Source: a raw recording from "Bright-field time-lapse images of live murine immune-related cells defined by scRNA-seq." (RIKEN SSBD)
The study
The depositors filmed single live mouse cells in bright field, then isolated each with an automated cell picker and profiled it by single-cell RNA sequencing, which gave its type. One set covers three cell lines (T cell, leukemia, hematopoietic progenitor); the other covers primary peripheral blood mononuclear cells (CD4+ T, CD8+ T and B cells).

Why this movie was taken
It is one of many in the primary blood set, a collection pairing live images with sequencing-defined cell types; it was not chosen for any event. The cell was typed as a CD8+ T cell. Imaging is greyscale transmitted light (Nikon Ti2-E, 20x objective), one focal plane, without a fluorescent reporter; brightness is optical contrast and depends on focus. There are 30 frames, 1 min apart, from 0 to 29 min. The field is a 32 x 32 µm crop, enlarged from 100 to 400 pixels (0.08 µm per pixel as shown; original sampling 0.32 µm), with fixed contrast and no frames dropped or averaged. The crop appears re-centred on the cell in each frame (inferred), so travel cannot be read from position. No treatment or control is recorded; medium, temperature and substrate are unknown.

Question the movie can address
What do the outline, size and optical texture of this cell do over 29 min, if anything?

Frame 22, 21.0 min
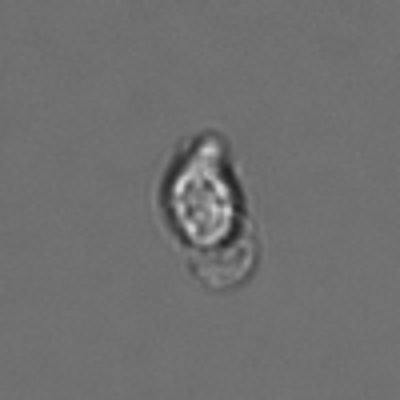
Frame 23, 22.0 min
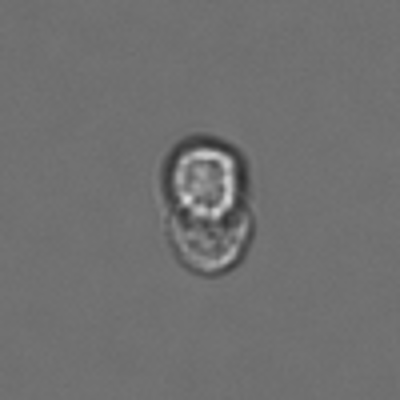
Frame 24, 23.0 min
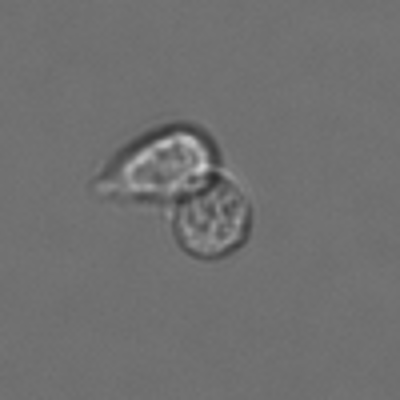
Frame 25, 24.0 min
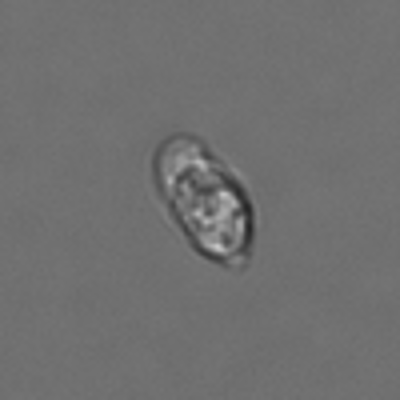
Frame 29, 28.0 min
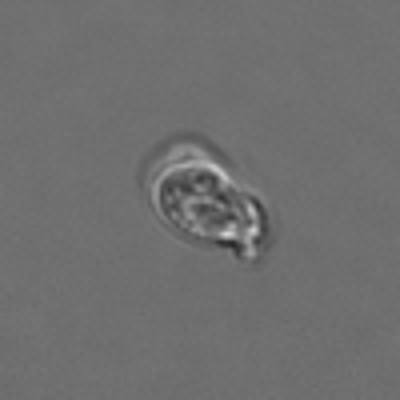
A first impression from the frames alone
Apparent handover of contents from the refractile body to the pale body within about one minute, with a partial return. Seen: at 23 min a refractile, tapered body and a granular pale body sit side by side. At 24 min one spindle carries the mottled contents on the pale body's former side, with a smooth, faint lobe where the refractile body lay. At 25 min a textured ring-like region lies again on the old side, over a mottled crescent. Inference: one lymphocyte may have squeezed its nucleus and cytoplasm into a large protrusion and partly sloshed back. Alternatively, two cells slid over or rotated around each other. The textured ring at 25 min weakens the simple reading that the old body had emptied for good at 24 min. Near-complete transfer of a lymphocyte's contents in about a minute would be unusual for a cell with so large a nucleus, and it decides which object is the sequenced cell.

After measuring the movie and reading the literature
Two overlapping bodies that swap optical contrast
In one filmed mouse T cell a second pale body appears and the optical contrast shifts from the first body to it, with a sharp step and a one-minute rebound, but the movie cannot tell two cells sliding over each other from one cell filling a protrusion.

The tests that would decide this, a nuclear or membrane label, the uncropped field and the library's doublet status, could not be run. What follows is one event in one movie.

For 17 minutes this CD8+ T cell is a solitary, refractile lymphocyte alternating between round and stretched shapes. A faint second outline then appears at its lower side and becomes a mottled disc. The reader's sequence is present: tapered body beside a disc at 23 min, a mottled spindle with a pale lobe at 24 min, a textured ring back on the old side at 25 min.

The refractile body's share of contrast falls from 0.94 at 17 min to 0.60 at 23 min, drops to 0.29, returns to 0.56 and settles near 0.30. Solitary frames give 0.91-0.97. The step and rebound survive small shifts of the hand-drawn outlines, but belong to an exchange lasting about 12 min.

Contrast is not contents. In a bright-field simulation a full cell in focus almost vanishes. With one focal plane, two bodies at different heights project onto each other, so stacking or tilting can mimic transfer. Minute spacing hides the path, and background noise changes over the same period. The crop also hides neighbours beyond 16 um.

Size does not settle it. Two outlines of about 26-32 um2 at 23 min, and a silhouette of 96 um2 against at most 81 for the cell alone, suggest two cells. The disc also has more contrast than a 1 um sheet in the model. But the refractile body's fitted volume falls from 141 to 103 um3 over 19-23 min, as transfer would predict; control fits scatter and focus affects the rim. The late lobe looks thin, and no neighbour is seen arriving, although the disc starts at the detection limit. In plate5_76 the silhouette grows nearly as much.

I put two overlapping cells at 0.45 and one cell filling a protrusion at 0.40. Cause and mechanism are untested.

The full sequence occurs in 0 of 5 other movies; milder lobes occur in 3 of 5, and plate7_2 and plate3_17 show no cell-sized second body. The record reports nothing. The nearest paper opened, PMC3777879, shows T cells squeezing cytoplasm and then nucleus through an endothelial barrier; a cell-sized swap with rebound and no known barrier was not found in print, but is not established here.

The useful result is a caution: from about 19 min the tracked object may not be one cell, so this movie's pairing with its transcriptome should be checked.

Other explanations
1. One cell fills a large protrusion and leaves a thin lobe: about 0.40. For: A's fitted volume declines; thin-looking final lobe; no visible neighbour beforehand; B appears on the side to which the crop moves (lag sign checked), about 8 um/min against a background pattern. But 3 of 4 movies tested shift the same way, so drift or a camera-fixed pattern may explain that. In plate8_72 an isolated cell makes and withdraws a granular lobe within about 6 min. Against: two cell-sized outlines at 23 min, B's contrast, and return of the ring at 25 min.
Area comparison is mixed: plate8_72 rises from 62 to 69 um2 (11%, or 18% against its later 58), but plate3_79 reaches 86 against about 70 and plate5_76 reaches 77 against about 55, close to the main movie's 96 against 65.

2. Focus or gain change with no rearrangement: about 0.08. The changing background noise supports a contribution. Against: outlines move, and bodies in one frame show different rim polarity.

3. Engulfment, division or another event: about 0.07. No furrow is seen, but without labels these are not excluded.

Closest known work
PMC3777879, nearest known, opened in excerpts: activated T cells send much of their cytoplasm through an endothelial wall, then squeeze the rigid nucleus through with myosin-IIA. Same: contents follow a leading protrusion. Different: a real barrier and labelled cells. Left as new, if one cell: cell-sized transfer with no known barrier and with a rebound. This is untested.

PMC7028084, opened in excerpts: reduced Arp2/3 makes primary T cells bleb. Same: lobes on primary T cells. Different: perturbed cells; whole-cell transfer does not appear in the excerpts.

PMC4522647, not opened (abstract): confined cancer cells move toward a very large leader bleb. Different cell type, and confined.

PMC6143661, not opened (abstract): activated CD8+ T cells aggregate through LFA-1 and ICAM-1. Relevant to two-cell contact only.

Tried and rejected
Size as a decisive test for two cells: rejected after matched-arc controls scattered widely and the model showed rim size depends on focus. Contrast as a direct measure of contents: rejected, a full cell in focus nearly vanishes. Crop motion as proof of migration: rejected, 3 of 4 movies shift the same way. Absence of B before 17 min as proof that it came from A: weak, since B at 17 min (rms 2.2) is within the largest background features of earlier frames (1.6-2.9), and it could lie under A. Rim fits of the bodies at 27 and 29 min: failed, bright and dark rims mix.

